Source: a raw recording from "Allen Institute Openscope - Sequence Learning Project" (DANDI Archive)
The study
Head-fixed mice on a running wheel passively watched three 2 s natural movie clips (A, B, C) while four visual cortical areas were imaged at two depths each. Sessions in random order came before and after training on the fixed sequence A-B-C. The study asks whether cortical neurons come to predict a learned sequence, and whether this is common to several areas.

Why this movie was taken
It is one of many recordings, from a random-order session with no earlier training on record; the excerpt was not chosen for its content. Awake female mouse 686385, 157 days old, Cux2-CreERT2;Camk2a-tTA;Ai93 (GCaMP6f in upper-layer excitatory neurons, brighter when a cell fires). Two-photon imaging of posteromedial visual cortex (PM), 175 µm deep, 26 min into the session. Left: fluorescence. Right: same field as dF/F against each pixel's median in this clip, 0 to +66%; flickering speckle is noise. 142 frames, about 0.42 s apart (4 raw frames averaged), 0 to 59.25 s; 1.21 µm per pixel; motion-corrected by the authors, smoothed. Clip onsets (s): A 32.8, 34.8, 40.8, 58.8; B 6.8, 10.8, 24.8, 36.8, 38.8, 48.8, 52.8, 54.8; C 0.8, 12.8, 20.8, 30.8, 44.8, 46.8, 56.8; otherwise grey. Mean running speed 0 cm/s, except -1 (42-45 s) and 1 (45-48 s).

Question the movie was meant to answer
Which cells change in fluorescence, when, and is there any relation to the clips or grey screen?

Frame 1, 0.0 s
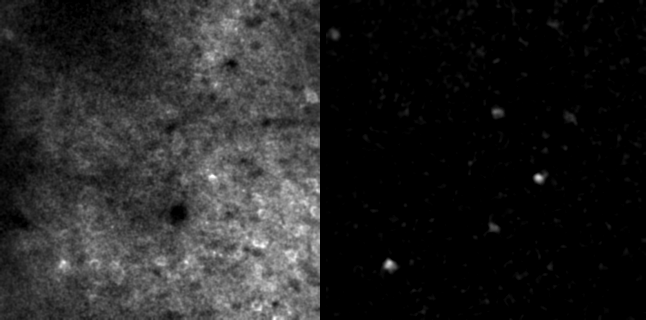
The tissue is layer 2/3 of the posteromedial visual area, a higher area that in mice receives input from primary visual cortex and shares in local recurrent circuits. The labelled cells are excitatory pyramidal neurons. When one fires, calcium enters through voltage-gated channels and binds GCaMP6f, which brightens within tens to hundreds of milliseconds and fades over roughly a second or less, so each signal summarises recent spiking. Many somata appear as faint rings because the indicator is largely excluded from the nucleus, set in a haze of labelled dendrites and axons. Blood vessels carry no indicator and probably make the round dark hole and the dark streaks.

The experiment asks whether such cells respond to particular clips and, after training, anticipate the next one. Here the order is random and no earlier training is on record, so any response should reflect the clip itself, behavioural state or spontaneous activity.

At this moment the population is sparsely active: two cells stand well above their own medians, one near the centre and one in the lower left, with about four weaker ones scattered between and beyond them. The mouse is still. Clip C begins only at 0.8 s, so it cannot have driven these cells; ongoing activity or calcium left from earlier firing could explain them.

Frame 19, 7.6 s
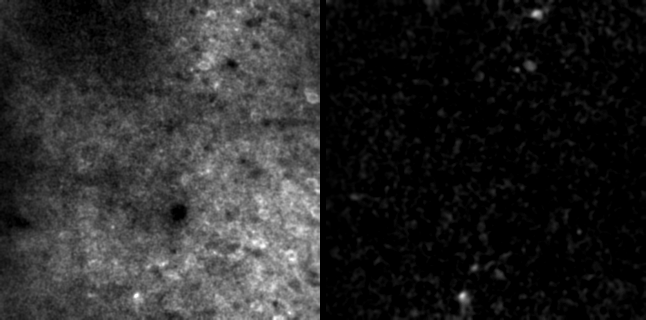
Activity passes from one small set of pyramidal cells to another, with no population-wide rise during either clip. The lower-left cell active at 0.0 s fires again at 0.8 s, and both early cells are near baseline by 1.3 s, as expected if spiking stopped and GCaMP6f released its calcium.

Clip C then brings two strong events. At 1.7 s a lower-right soma flares with several dendrites, so calcium probably rose through the whole cell during a burst. A soma just left of centre peaks at 2.1 s, 1.3 s into C, and is already fading at 2.5 s, when a close neighbour joins it weakly. Both strong cells are candidate C responders, which later Cs can test.

On grey, an upper-right soma is bright at 3.4-3.8 s, at baseline at 4.2 s, bright again at 4.6-5.0 s and quiet by 5.9 s, so it fired two separate bursts. A cell just below the round vessel flares with the first. They could be responding to C's offset, but spontaneous recurrent drive is equally plausible.

At 7.6 s, 0.8 s into B, one cell near the top edge and one near the bottom are active. They are candidate B responders, which B's return at 10.8 s can test.

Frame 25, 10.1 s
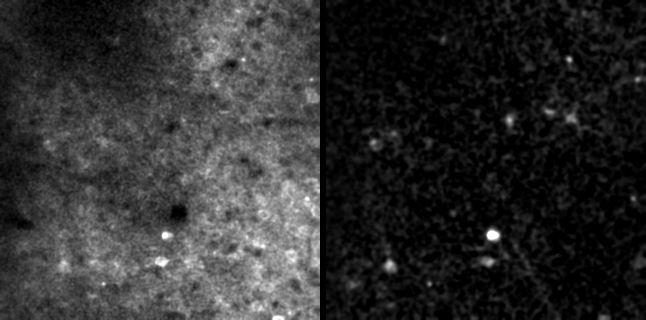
As B ends the population stays sparse and different neurons take over on grey, so no group of cells follows the whole clip. The lower candidate B responder has nearly faded by 8.0 s and the upper one by 8.4 s, consistent with brief firing early in B. Weaker cells near the centre and below the vessel follow at 8.0 to 8.4 s, and at B's offset only a small upper spot is clearly active.

At 9.2 s a left-hand soma brightens strongly along with thin neurites, so calcium probably rose through the cell and its processes during a burst. It dims by 9.7 s and is near baseline by 10.1 s. An offset response or spontaneous firing could explain it.

At 10.1 s the cell below the vessel, weakly active at 8.4 s, becomes very bright, with several weaker ones elsewhere. This is still grey, 0.7 s before the next B. Diffuse dF/F rises with them, while the tissue pattern stays in place, so this is probably a loose co-activation from ongoing recurrent input, with local axons and dendrites taking part.

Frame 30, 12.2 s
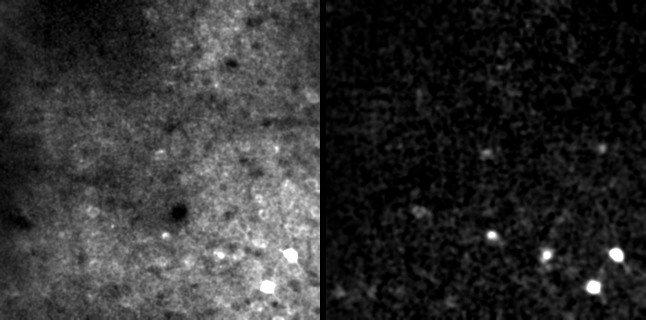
Several pyramidal cells fire together across the end of grey and B's first moments, the densest event so far. A lower-left soma, the one active at 0.0 and 0.8 s, and an upper-right soma were already rising at 10.1 s. Both are near maximum at 10.5 s with the cell below the vessel, and all three fade from 10.9 s, as calcium is cleared. Since they began before B at 10.8 s, spontaneous recurrent drive probably started them.

An upper soma also rises before B. It is strong at 10.9 s, absent at 11.3 s, strong at 11.8 s and gone at 12.2 s, so it probably fired two short bursts. At 11.3 s a left-hand cell lights up with a neurite, then fades.

The cell below the vessel fires again by 12.2 s, 1.4 s into B, when three lower-right cells jump from baseline to very bright. They may share input from a late feature of B or be spontaneously co-active. The earlier candidates show no clear repeat of their early-B response.

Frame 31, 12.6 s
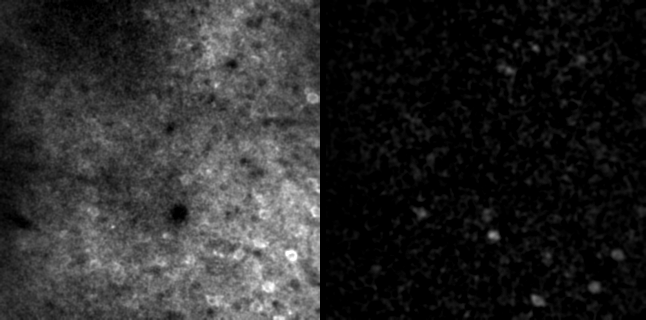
The three lower-right pyramidal cells lose most of their signal within 0.42 s, suggesting that their burst stopped while clip B was still on, since C replaces B only at 12.8 s. All were bright at 12.2 s. Two are now weak in dF/F, one of them a ring with a dark nucleus, and the third has almost vanished. A fall to about a third or less in one frame is plausible for GCaMP6f after a short burst (its decay half-time was about 0.3 s after five spikes in hippocampal dendrites, PMC5138832).

The cell below the vessel dims less and keeps a moderate signal, so its calcium may be clearing more slowly or it may still be firing. The tissue pattern does not change, so the synchrony of the three is probably real. One event cannot separate shared input from B from chance or local recurrent drive.

A cell near the bottom edge rises weakly, so turnover continues without broad recruitment.

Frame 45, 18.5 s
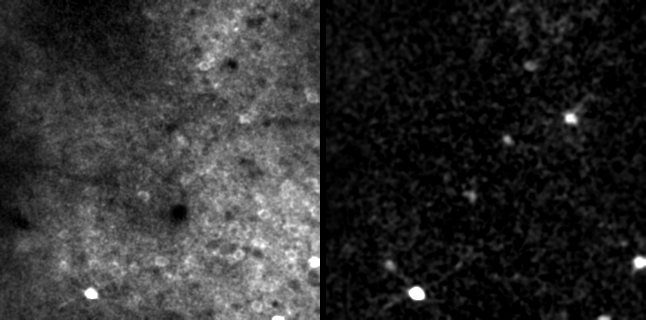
The most strongly active pyramidal cells now fire on grey, not during clip C. Early in C, at 13.4 s, a left-hand soma is bright while few others are active. It is the cell that fired on grey at 9.2 s, and it returns moderately at 15.1 s, just after C ends, so it is unlikely to be selective for C. Late in C, at 14.3 s, the soma just left of centre and its close neighbour brighten weakly. They also fired late in the first C, so a late-C response is worth testing at 20.8 s.

An upper-right soma flares alone at 15.1 s, 0.3 s after C. At 16.4 s another left-hand cell is active and a thin branching neurite lights up from a small bright spot, probably calcium in a dendrite of a cell lying largely outside this plane.

A lower-left soma is very bright from 17.6 s, with neurites visible by 18.5 s, so it probably fired repeatedly. By then an upper-right soma with a process and two cells at the field edges join it. This upper-right soma and a second lower-left soma rise together, as they did at 10.5 s. Spontaneous recurrent drive fits better than a C-offset response, 3.7 s after C ended.

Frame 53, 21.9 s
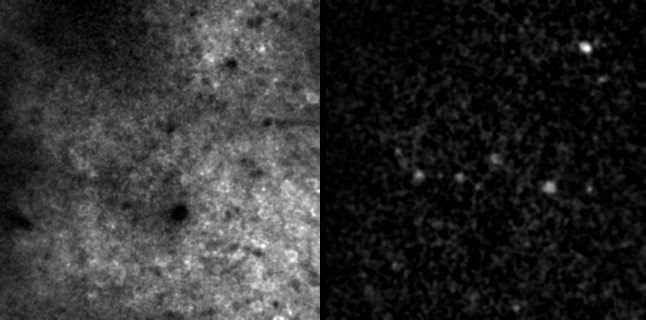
The population's grey-screen firing builds to a second burst just before clip C, then largely stops early in C. The lower-left cell is still bright at 18.9 s, then fades stepwise to a weak signal by 20.6 s, as expected when firing stops and calcium is cleared. The cell at the right edge shows neurites at 18.9 s, dims by 20.2 s and is very bright again at 20.6 s, so it probably burst a second time. Other cells take brief turns near the bottom, and an upper soma with a short process flares at 20.6 s, around C's onset at 20.8 s.

By 21.4 s, 0.6 s into C, all the strong somatic signals are gone. Diffuse dF/F stays raised, however, so the local axons and dendrites remain active and C is not silencing the tissue. The bursting cells may simply have stopped.

At 21.9 s, 1.1 s into C, a different upper-right soma brightens. It was weakly active at 13.9 s, also 1.1 s into C, so it is a candidate mid-C responder. The soma just left of centre begins to rise too. The left-hand soma active early in the last C is quiet, so that response did not repeat.

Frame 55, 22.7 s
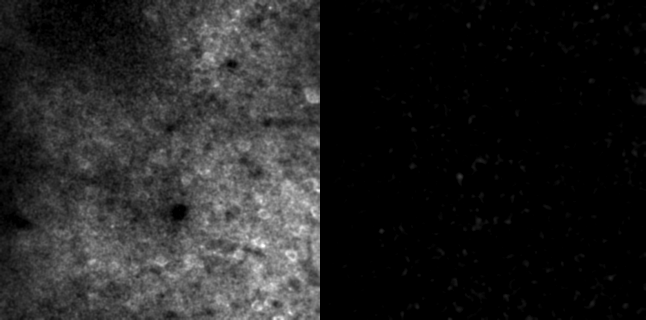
Clip C's second half again drives the soma just left of centre, and the field then falls nearly silent. This pyramidal cell is weakly active at 21.9 s and very bright at 22.3 s, 1.5 s into C, so it probably fired a burst as its neighbours went quiet. It is the soma that peaked 1.3 s into the first C and brightened weakly 1.5 s into the second. It has been quiet during the two B clips and the grey between, so it probably responds to a late feature of C. C's return at 30.8 s can test this.

By 22.7 s, just before C ends, only a trace remains in it. The loss is steep, but the tissue pattern is unchanged, so a short burst followed by fast calcium clearance is the simplest reading. Diffuse dF/F also falls by several percent across the field. The surrounding dendrites and axons have therefore probably become less active. A similar fall came around the end of the two earlier Cs, which could be inhibition or loss of drive at that point in the clip.

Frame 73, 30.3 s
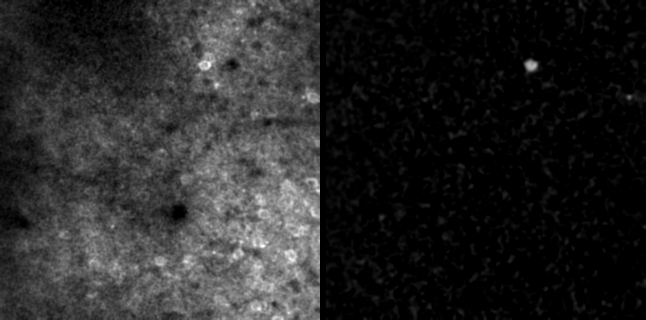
The pyramidal cells stay almost silent on grey after clip C, then single neurons take turns around clip B. At 24.4 to 24.8 s, as grey ends, the lower-left and upper-right somata that fired together at 10.5 and 18.5 s rise weakly together again.

The left-hand soma that has fired on grey and in C peaks at 26.1 s, 1.3 s into B, so it follows no single clip. At 26.5 s, 1.7 s into B, a lower-right soma is very bright. It lies about 15 µm from one of the three cells that flared 1.4 s into the previous B but is a separate neighbour. A late-B response is worth testing at 36.8 s.

By 27.7 s, 0.9 s after B, that cell is silent and a soma below the round vessel is intensely bright for one frame. It sits nearly 50 µm from the cell that fired at 10.1 s, so this is another neuron. By 29.0 s the upper soma active around 10.9-11.8 s begins to brighten. It is a clear ring by 30.3 s, still on grey, so C's return at 30.8 s cannot have started it; spontaneous recurrent drive is likelier.

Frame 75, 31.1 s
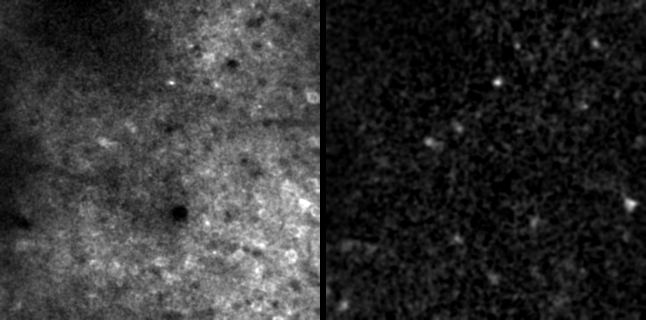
Active firing passes between pyramidal cells around clip C's onset, and this time C does not bring immediate quiet. The upper soma seen at 30.3 s drops to a trace by 30.7 s, so its burst probably ended before C. At 30.7 s the left-hand soma and a cell at the right edge are suddenly bright. C starts at 30.8 s, which leaves almost no time for visual delay and GCaMP6f's rise, so these cells were probably already firing on grey. The left-hand soma has fired on grey and in both B and C, which fits spontaneous activity.

By 31.1 s, early in C, the left cell has dimmed and the edge cell is nearly gone, while a lower cell near the right edge and a compact upper spot, perhaps a neurite or the tip of a soma, become bright. Several weaker signals are scattered elsewhere, and diffuse dF/F rises to its highest so far. The tissue pattern stays the same, so this is probably a real, brief rise in neuropil activity as well as in somata. It argues against C's onset suppressing the population.

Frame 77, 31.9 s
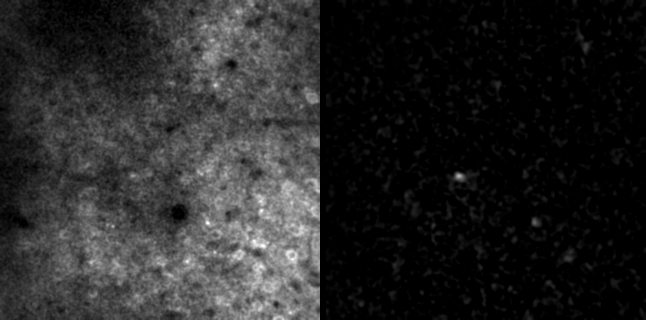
Active firing narrows to a few pyramidal cells midway through clip C, and the soma just left of centre fires again. It is weakly active at 31.5 s and brighter at 31.9 s, 1.1 s into C. This is the soma that fired late in all three earlier Cs, so it has now answered four of four, more weakly this time than at 22.3 s. A response to C's content is the best explanation, with trial-to-trial changes in how many spikes it adds.

A soma beside the round vessel rises from a weak signal at 31.1 s to very bright at 31.5 s, then falls to a modest one by 31.9 s, consistent with a brief burst and calcium clearance. It is not the cell that fired at 10.1 s nor the one at 27.7 s; several neurons lie around this vessel. The right-edge cell dims and disappears over the same period.

By 31.9 s diffuse dF/F has fallen across the field from its peak at 31.1-31.5 s, as it did late in the previous C. The tissue pattern is unchanged, so the surrounding neuropil has probably become less active. Whether C causes this is open.

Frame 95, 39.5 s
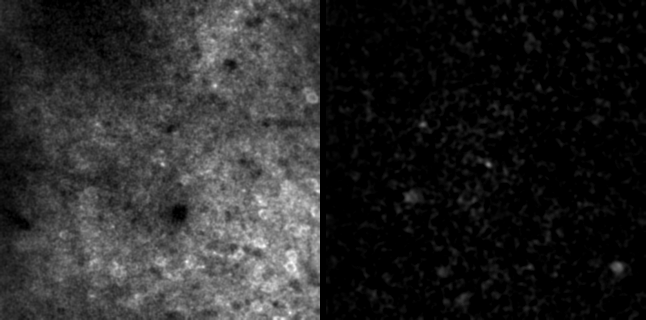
A single upper-right pyramidal cell fires at the start of both A clips, while other cells keep taking sparse turns through A, A, B and B. This soma begins to rise in the frame at A's onset, is intensely bright at 33.2 s, 0.4 s into the first A, and is silent by 34.0 s. It rises again at 34.9 s and is intensely bright at 35.3 s, 0.5 s into the second A, then fades at 35.7 s. It was quiet throughout earlier B, C and grey, so an early-A response is likely. A's return at 40.8 s can test it. The soma just left of centre stays silent in A and B.

Other cells fire once: at 33.6 s a soma near the upper vessel is very bright with a long process, and a lower-right soma is active at 35.7 s. Left-hand and right-edge cells are bright at 37.0 s, only 0.2 s into B, so their firing probably began during A.

At 38.2 s, 1.4 s into B, the lower-right soma that fired 1.7 s into the previous B is bright again and still moderately active at 39.5 s. This supports a late-B response, though it was quiet in the first two Bs.

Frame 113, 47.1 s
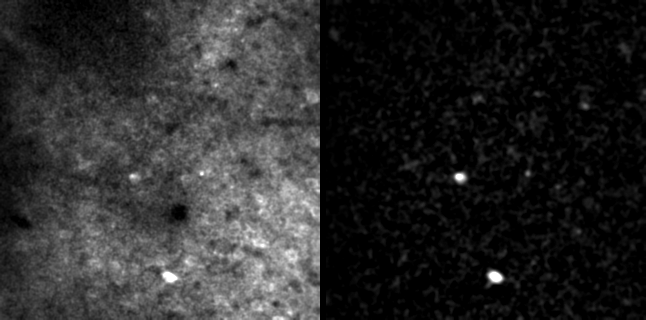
Clips A and C each call up their own pyramidal cell again, with a strong co-activation on grey between them. The upper-right A soma rises in the frame at A's onset, which spans 40.8-41.2 s, stays intensely bright at 41.2-41.6 s and fades by 42.4 s. It has now fired at the start of three of three As and clearly at no other time. Two other right-edge cells are active at 42.0 s.

At 42.9 to 43.3 s, within 0.5 s of A's end, a lower cell with visible dendrites, one just below the vessel and several others are intensely bright. Slight wheel movement falls in this period, so arousal could contribute, as could A's offset or ongoing recurrent drive. Diffuse dF/F is low meanwhile, so wider neuropil activity does not rise with them. The lower cell dims by 44.1 s while an upper soma flares, and is bright again by 46.6-47.1 s, so it follows no single clip.

The soma just left of centre rises from 45.4 s, peaks at 46.2 s, 1.4 s into the first C, and is still bright at 47.1 s as the second C begins. This is its fifth C in five and its strongest response, again joined weakly by its close neighbour.

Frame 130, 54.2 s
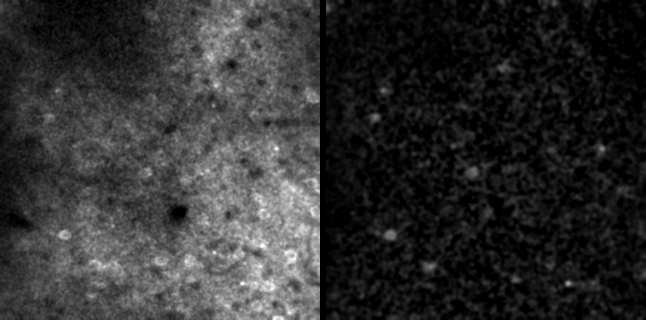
Clip C drives its left-of-centre soma once more, and pyramidal firing then thins through B and the grey after it. The soma has returned to baseline at 47.9 s after the previous C, then rises anew at 48.3 s, 1.5 s into this C, and lasts to 49.2 s. This second rise shows new firing locked to the repeated clip, smaller than the last, perhaps through adaptation. Its close neighbour rises with it. An upper-left soma and a lower-right soma are also intensely bright at 48.3 s and gone by 49.6 s, leaving weak signals during B, including a short neurite at 50.4 s.

The late-B candidate weakens: its lower-right soma is silent in the B at 48.8 s and at 54.2 s, 1.4 s into the next. The soma that fired late in C is a different lower-right cell.

At 51.7 s, on grey, diffuse dF/F drops, probably through lower neuropil activity, between single bursts at 51.3 s and in a lower-left soma at 52.1 s. Two cells bright at 52.9 s, 0.1 s into B, already show weak signals at 52.5 s, so they began on grey. One lies about 20 µm from the C soma and is a separate cell, as is a third weakly active at 54.2 s; the C soma itself stays silent.

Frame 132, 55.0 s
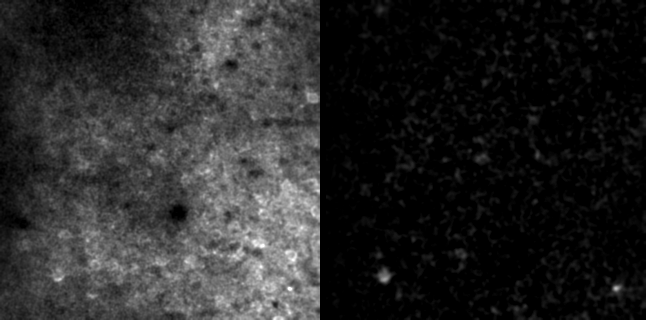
A single pyramidal cell fires strongly as clip B ends, and activity then thins out as B repeats. This lower-left soma is modestly active at 53.8-54.2 s and intensely bright at 54.6 s, 1.8 s into B, while most of its weakly active neighbours fade. It probably added a burst to ongoing firing. It also fired briefly at 47.5 s, early in a C, so it is not selective for B. The immediate repeat of B can test for a late-B response at about 56.6 s.

By 55.0 s, 0.2 s into the new B, its dF/F has vanished and only a faint soma ring remains. The same cell vanished within about one frame at 47.5 s, and the tissue pattern does not change, so a very short burst with fast calcium clearance is likelier than a loss of focus.

A different soma below it and a compact lower-right spot, perhaps a neurite or soma tip, appear together at 55.0 s. The soma also brightened 0.3-0.4 s into the Bs at 38.8 and 48.8 s, so it is a weak early-B candidate, though at 48.7 s it had begun to rise before B.

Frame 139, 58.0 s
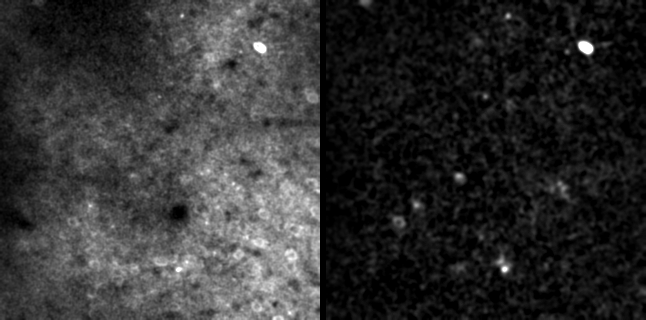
The pyramidal cells nearly fall silent as clip B repeats, then several C-related cells become active in clip C. The left-hand soma that fires in many conditions is very bright 0.7 s into B, weak by 55.9 s and near baseline by 56.3 s, consistent with a brief burst followed by calcium clearance. The lower-left late-B candidate stays silent from 55.0 to 57.1 s, so its earlier burst was not a reliable response to B.

At 57.6 s, 0.8 s into C, an upper-right soma brightens, and by 58.0 s it is intensely bright, suggesting calcium accumulating during continued firing. It is the soma that fired 1.1 s into the C at 20.8 s, more weakly in those at 12.8 and 30.8 s, and not in the other three. This fits an unreliable mid-C response. The soma beside the vessel that flared 0.7 s into the C at 30.8 s is also active at 57.6 s, at nearly the same point in the clip.

By 58.0 s, 1.2 s into C, the soma just left of centre is rising once more. Diffuse dF/F rises too while the tissue pattern holds, suggesting wider neuropil activity.

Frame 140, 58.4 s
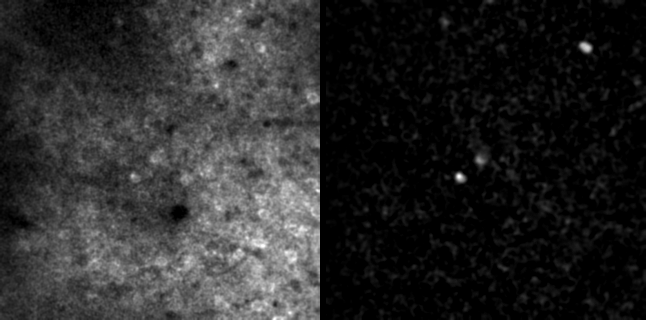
The soma just left of centre reaches its response to clip C, now seen in all seven Cs, as other pyramidal cells go quiet. Modestly active at 58.0 s, it brightens by 58.4 s, 1.6 s into C, and its close neighbour rises from baseline to a weaker signal. The neighbour has risen with it late in most Cs, so the two probably share an input carrying a late feature of C, or excite one another. Such timing fits the brief movie-fields reported for many neurons in PM and its neighbour AM (PMC10619982).

The upper-right soma falls from intense to moderate dF/F by 58.4 s, probably because its burst is ending and calcium is being cleared.

The lower spot with its process and the left-hand ring-shaped soma vanish within one frame, and diffuse dF/F falls. The tissue pattern does not change, so these cells and the local neuropil probably became less active, as in several earlier Cs.

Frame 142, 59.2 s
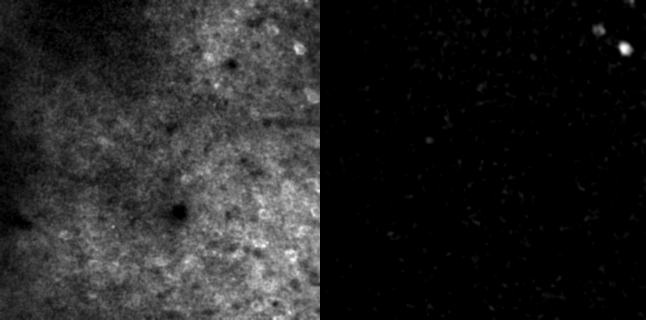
The upper-right A soma fires at the start of clip A for the fourth time in four. It shows a weak signal in the frame that opens at A's onset, 58.8 s, and is intensely bright by 59.2 s, 0.4 s into A, with a weaker neighbour. Its rise in the onset frame of every A points to a response to the clip's first moments. Because the clips come in random order and A has followed C, A and B alike, the clip itself explains this better than anticipation.

The three cells active late in C are near baseline by 58.8 s and diffuse dF/F falls. The left-of-centre soma dropped as quickly after its burst at 22.3 s, and the tissue pattern is unchanged, so its firing probably stopped and calcium cleared quickly.

Over this minute sparse turnover continues on clips and grey alike, but within it one cell marks the start of A and another the later part of C.

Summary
Layer 2/3 pyramidal cells in PM combine visual and recurrent inputs; when they fire, calcium enters and GCaMP6f brightens. Throughout this minute activity stayed sparse: usually one to several somata were clearly active while most stayed near baseline, and the active set changed within seconds. Within this turnover two cells followed the clips. An upper-right soma fired at the start of all four A clips, and a soma just left of centre fired late in all seven C clips. Many others did not follow a clip, such as a left-hand soma that fired on grey (9.2 and 30.7 s), in C (13.4 s) and in B (26.1 and 55.5 s). The densest co-activation built up on grey and ran into B (10.1-10.9 s); another came on grey at 42.9-43.7 s, near slight wheel movement. Bright signals typically fell to about 40% in one 0.42 s frame, and some much further. No focus change was detected at these losses, so short bursts and fast clearance explain them better than axial movement.

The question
Yes, for a few cells. The A soma rose in the frame at A's onset and peaked 0.4-0.5 s in (33.2, 35.3, 41.2 and 59.2 s), to 65-125% dF/F, and stayed at or below about 12% away from A. The C soma peaked 1.1-1.9 s into every C (2.1, 14.3, 22.3, 31.9, 46.2, 48.3 and 58.4 s), with sizes from about 20% to over 120%. Shuffling the clip order rarely or never gave such selectivity. In another recording of this field, a day later and after a training session, the same two somata answered five of seven As and six of nine Cs. Weaker candidates are the C soma's neighbour (late C), another upper-right soma (four of seven Cs) and a lower-right soma (late B at 26.5 and 38.2 s, but not most Bs). Other cells fired on grey or without a consistent relation. One minute with four to eight repeats per clip leaves weaker responses undecided. With random order and no earlier training on record, it cannot test learned prediction.

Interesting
1. A lower-left and an upper-right soma about 280 µm apart rose together at 0.8, 10.5, 18.5 and 24.8 s, mostly on grey (correlation 0.83, above every time-shifted comparison). They may belong to a recurrent group or share a spontaneous input. Confidence is moderate, because the pair was picked from many. Their correlation through the whole session's grey periods would test this.

2. Neurites lit up with a soma at 1.7 and 9.2 s, and a branching neurite brightened from a small spot at 16.4 s. Back-propagating spikes could explain the first two; the third may be a dendrite of an out-of-plane cell, or a local dendritic event. I am fairly sure of the signals, but not of their cause. Fast volumetric imaging of sparsely labelled cells could separate these.

3. Diffuse dF/F fell around the end of several C clips, most clearly at 22.7, 32.4 and 58.8 s, as the C soma's response ended. The neuropil may lose drive, or inhibition may rise, at that point in the clip. It also fell on grey (51.7 s), and I noticed the pattern only afterwards, so confidence is low. Averaging neuropil over all C repeats, with pupil recording for arousal, would test it.

